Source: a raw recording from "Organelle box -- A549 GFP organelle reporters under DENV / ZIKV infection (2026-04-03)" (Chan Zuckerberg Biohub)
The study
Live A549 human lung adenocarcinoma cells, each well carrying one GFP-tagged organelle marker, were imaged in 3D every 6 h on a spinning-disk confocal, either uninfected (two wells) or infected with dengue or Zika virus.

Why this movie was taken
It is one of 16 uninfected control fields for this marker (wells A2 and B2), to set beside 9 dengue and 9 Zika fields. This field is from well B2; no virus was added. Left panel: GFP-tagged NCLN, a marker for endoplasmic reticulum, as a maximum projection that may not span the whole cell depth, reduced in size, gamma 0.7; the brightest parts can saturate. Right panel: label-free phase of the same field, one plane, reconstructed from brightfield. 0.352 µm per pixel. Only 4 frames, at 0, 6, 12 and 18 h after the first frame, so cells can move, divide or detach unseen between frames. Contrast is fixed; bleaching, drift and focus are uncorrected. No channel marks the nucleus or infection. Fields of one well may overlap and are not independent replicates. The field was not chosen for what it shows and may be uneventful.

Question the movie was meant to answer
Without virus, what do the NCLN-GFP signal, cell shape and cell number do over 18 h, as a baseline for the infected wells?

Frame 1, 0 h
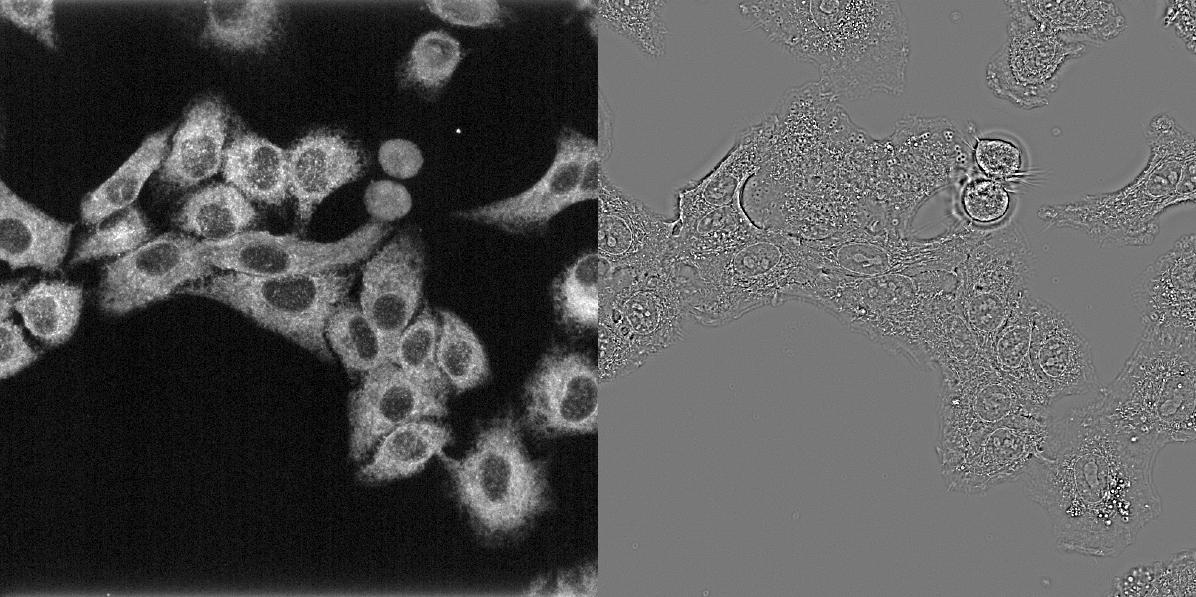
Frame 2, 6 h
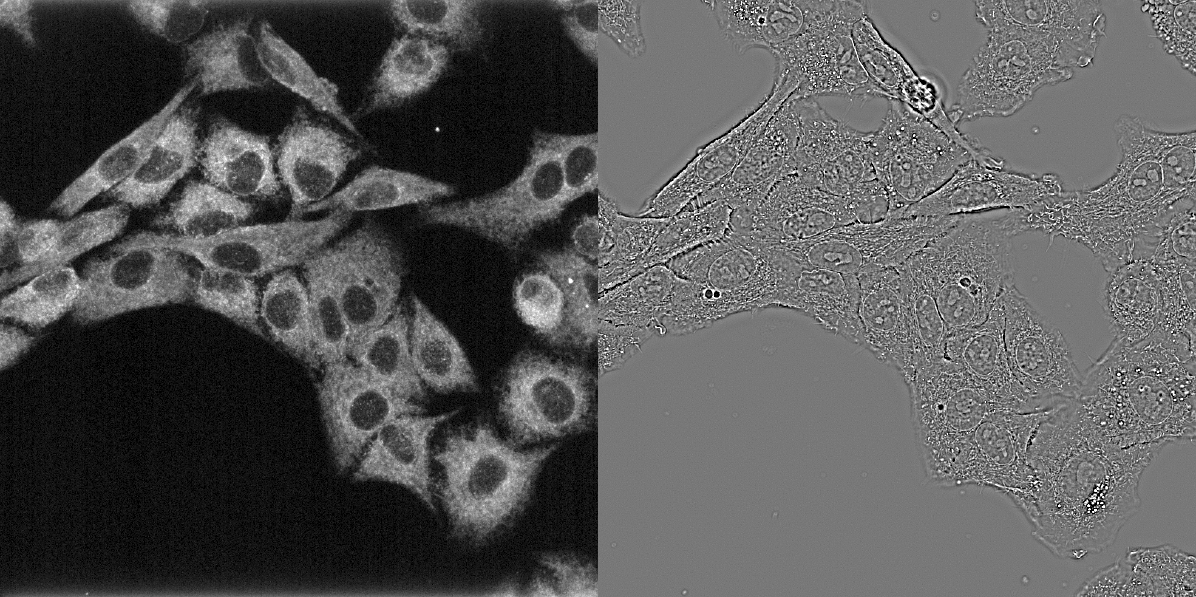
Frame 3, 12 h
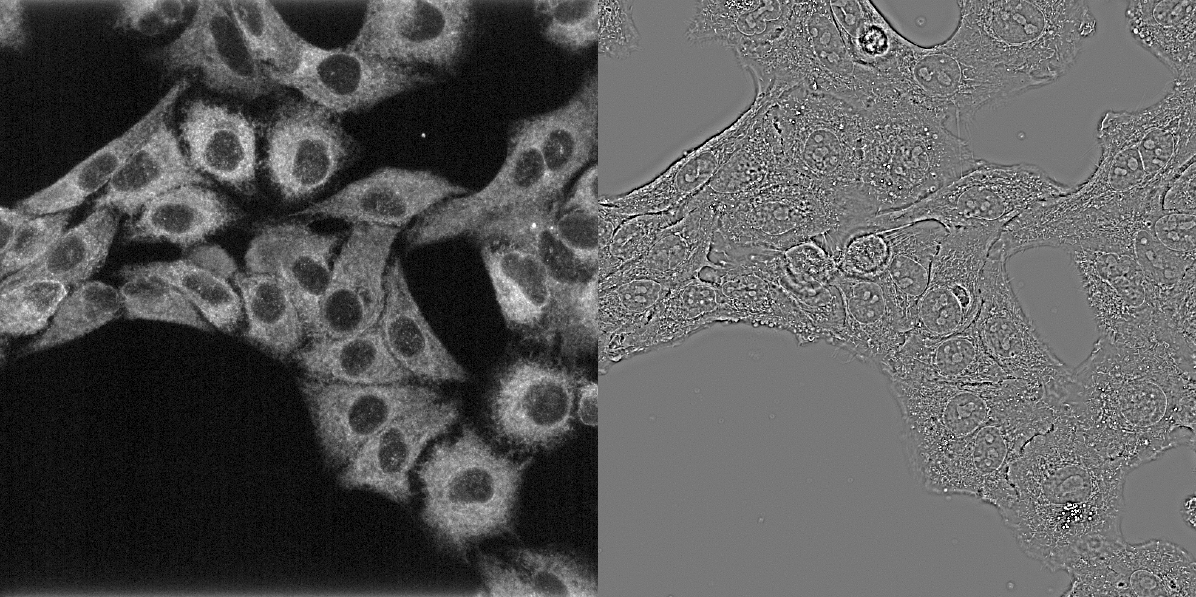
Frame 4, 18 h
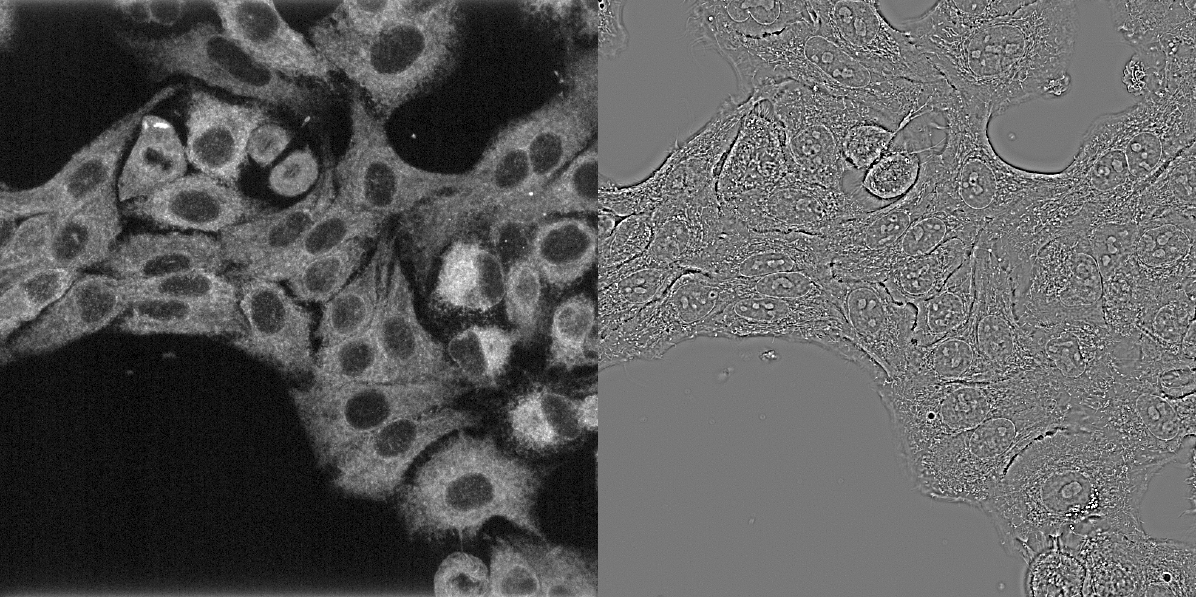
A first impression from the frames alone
Dense one-sided ER comes with a flattened, kidney-shaped or crescent-shaped nucleus, as if an ER mass presses on it. Frames: the earlier notes describe the one-sided NCLN, but the nuclear void changes shape too. At 6 h it is small and pushed to one edge. At 12 h it is large and lobed, with ER filling the concave side. At 18 h two cells show a void flattened against the cell margin with a sharp border toward a void-free, granular ER mass. Ordinary spread neighbours keep oval, central nuclei. Established knowledge: overexpressed ER membrane proteins with weakly dimerising tags can stack ER into organised smooth ER, and a centrosomal or Golgi cluster or an aggresome can indent a nucleus. Inference: this may be a discrete juxtanuclear ER compartment, not just thicker cytoplasm, perhaps tied to the tag, stress or crowding. It matters as a control because flaviviruses also produce dense perinuclear ER. Thick cytoplasm in a compact cell remains a strong alternative, and these may not be the same cells in each frame.

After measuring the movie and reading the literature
ER gathers on one side without added virus
In one uninfected field, three neighbouring lung cancer cells had most of their endoplasmic reticulum signal on one side of the nucleus at 18 h, but of four such nuclei traced only one, uncertainly, had more than a slight dent facing it.

The tests that would decide this claim could not be run: NCLN per volume needs the z-stacks, and nuclear deformation against equally compact cells with symmetric ER needs a matched, stained group. No cause is tested here.

What is seen is one-sided ER. Three neighbouring cells at 18 h, not two, hold most NCLN-GFP on one side of the nucleus, with ring intensity 1.7 to 3.7 times the opposite side and no saturation where sampled. The phase plane shows granular cytoplasm there too, so projection did not create the asymmetry.

Projection did create part of the nuclear shape. At 6 h the small void at one edge is mostly ER overlapping a larger rounded nucleus. At 18 h about a third of cell A's traced nucleus is hidden. At 12 h the nucleus is bilobed, but its deep notch faces away from the ER. Only 1 of 4 traced nuclei, A, has an ER-facing dip over 3 px, and that trace is uncertain; all four solidities lie within the ordinary range. A flat ER-facing border is fair; a pressed, kidney-shaped nucleus is not shown. A weak asymmetry-solidity correlation favours the first reader, but rests on segmentation that missed most of these cells.

The inferred reading is a compact polarised cell, nucleus at one margin and ER-rich cytoplasm opposite. Thickness alone is doubtful, since rounded cells peak near 100 and the masses at 141-183, but a maximum projection cannot settle it. A discrete ER compartment remains possible.

As a control, the strict pattern appeared in 2 of 3 other uninfected movies at early frames (3 of 45 crops), against 6 of 15 Zika and 0 of 15 Dengue crops. At 18 h those three controls gave 0 of 30, with four moderate crops, Zika gave seven cells and Dengue none. It therefore looks commoner in the one Zika field, but other scores disagree: automatic asymmetry was no higher there than in one control, and core compactness did not separate conditions. Galleries used only the brightest patches and blinding was imperfect. Strict crops at 0 h in both control wells make stray virus less likely, not impossible.

No paper accompanies the record. Nearest is PMC13288479: in infected A549 cells ER gathers on one side, with mock ER called symmetric. PMC9120458 links perinuclear ER gathering to nuclear movement in uninfected fibroblasts. What is left as new is modest: a few A549 cells without added virus show one-sided NCLN-GFP, so that feature alone should not score infection.

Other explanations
(a) Discrete juxtanuclear ER compartment (organised smooth ER, aggresome-like cluster, sheet stack) pressing on the nucleus: 0.17. For: sharp border, brighter than rounded cells, dip in A. Against: dip over 3 px in only 1 of 4 nuclei; 12 h notch faces away; broad mass in A and C. Untested: markers, electron microscopy.
(b) Centrosome/Golgi-side ER crowding in a migrating cell with displaced nucleus: 0.18, overlapping the leading explanation. For: the mass is on the gap side at 12 h and, judged from the earlier gap, in A. Against: in B it is on the side away from the former gap. Untested: no centrosome or Golgi marker.
(c) Stray virus in an uninfected well: 0.05. For: three neighbouring cells at 18 h, and only the Zika field matched in the strict 18 h gallery. Against: strict crops at 0 h in one field of each control well. No infection channel, so not excluded.
(d) Projection or display artefact as the main cause: 0.05. Overlap does explain the 6 h void and about a third of A's, but one-sidedness is matched by granularity in the independent phase plane; gamma was removed before measuring.

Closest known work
Nearest, passages read: PMC13288479: in A549 cells, West Nile and Zika replication vesicles cluster on one side of the nucleus; concentrated ER (calnexin) is shown for West Nile, and mock calnexin is described as symmetric. Same: cell line, one-sided dense ER. Differs: fixed, infected, antibody stain; no nuclear dent in the passages retrieved. Left as new: a few uninfected A549 cells with one-sided NCLN-GFP; this does not contradict the paper, whose mock images and counts I did not see.
PMC9120458 (passages read): perinuclear ER accumulates as the nucleus moves rearward in uninfected wound-edge fibroblasts, needing Climp-63. Same: ER gathering with nuclear displacement. Differs: fibroblasts, LPA stimulus, no flattened nucleus in the passages read.
PMC10754076 (passages read): Zika gathers ER into 50-300 µm2 perinuclear compartments, compared with hand-chosen perinuclear regions in uninfected cells. Differs: infection.
PMC8327139 (passages read): overexpressed NOMO, the NCLN partner, imposes ER sheets; NCLN or TMEM147 depletion did not rearrange the ER. Differs: no NCLN-GFP one-sided mass.
PMC13517270 (one passage read): Zika NS3 forms a compartment from ER.
Abstracts only: PMC2737311, PMC3618057 (organised smooth ER; the first argues GFP dimerisation does not explain the calnexin case), PMC3447744 (kidney-shaped nucleus in cytomegalovirus infection), PMC7708840 (Zika central ER).

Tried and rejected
Automatic void segmentation missed or mis-cut most target cells. Its asymmetry score did not set Zika apart: 90th percentiles were main 0.62, other controls 0.98, 0.80, 0.67, Zika 0.89, Dengue 1.43. Bright-patch counts were common in every movie, and Dengue and one A2 field had the highest bright-tail ratios. Core compactness failed for B and did not separate conditions. Shuffled galleries: some crops were recognisable, several crops hit one cell, early frames may repeat cells, and only the brightest patches were scored, so they give no frequency per cell. Hand traces were made once, unblinded. Cell identity across 6 h gaps was not established. One sampling point for the 12 h cell in a check fell on background; a check replaced it. No matched compact-cell comparison was made.

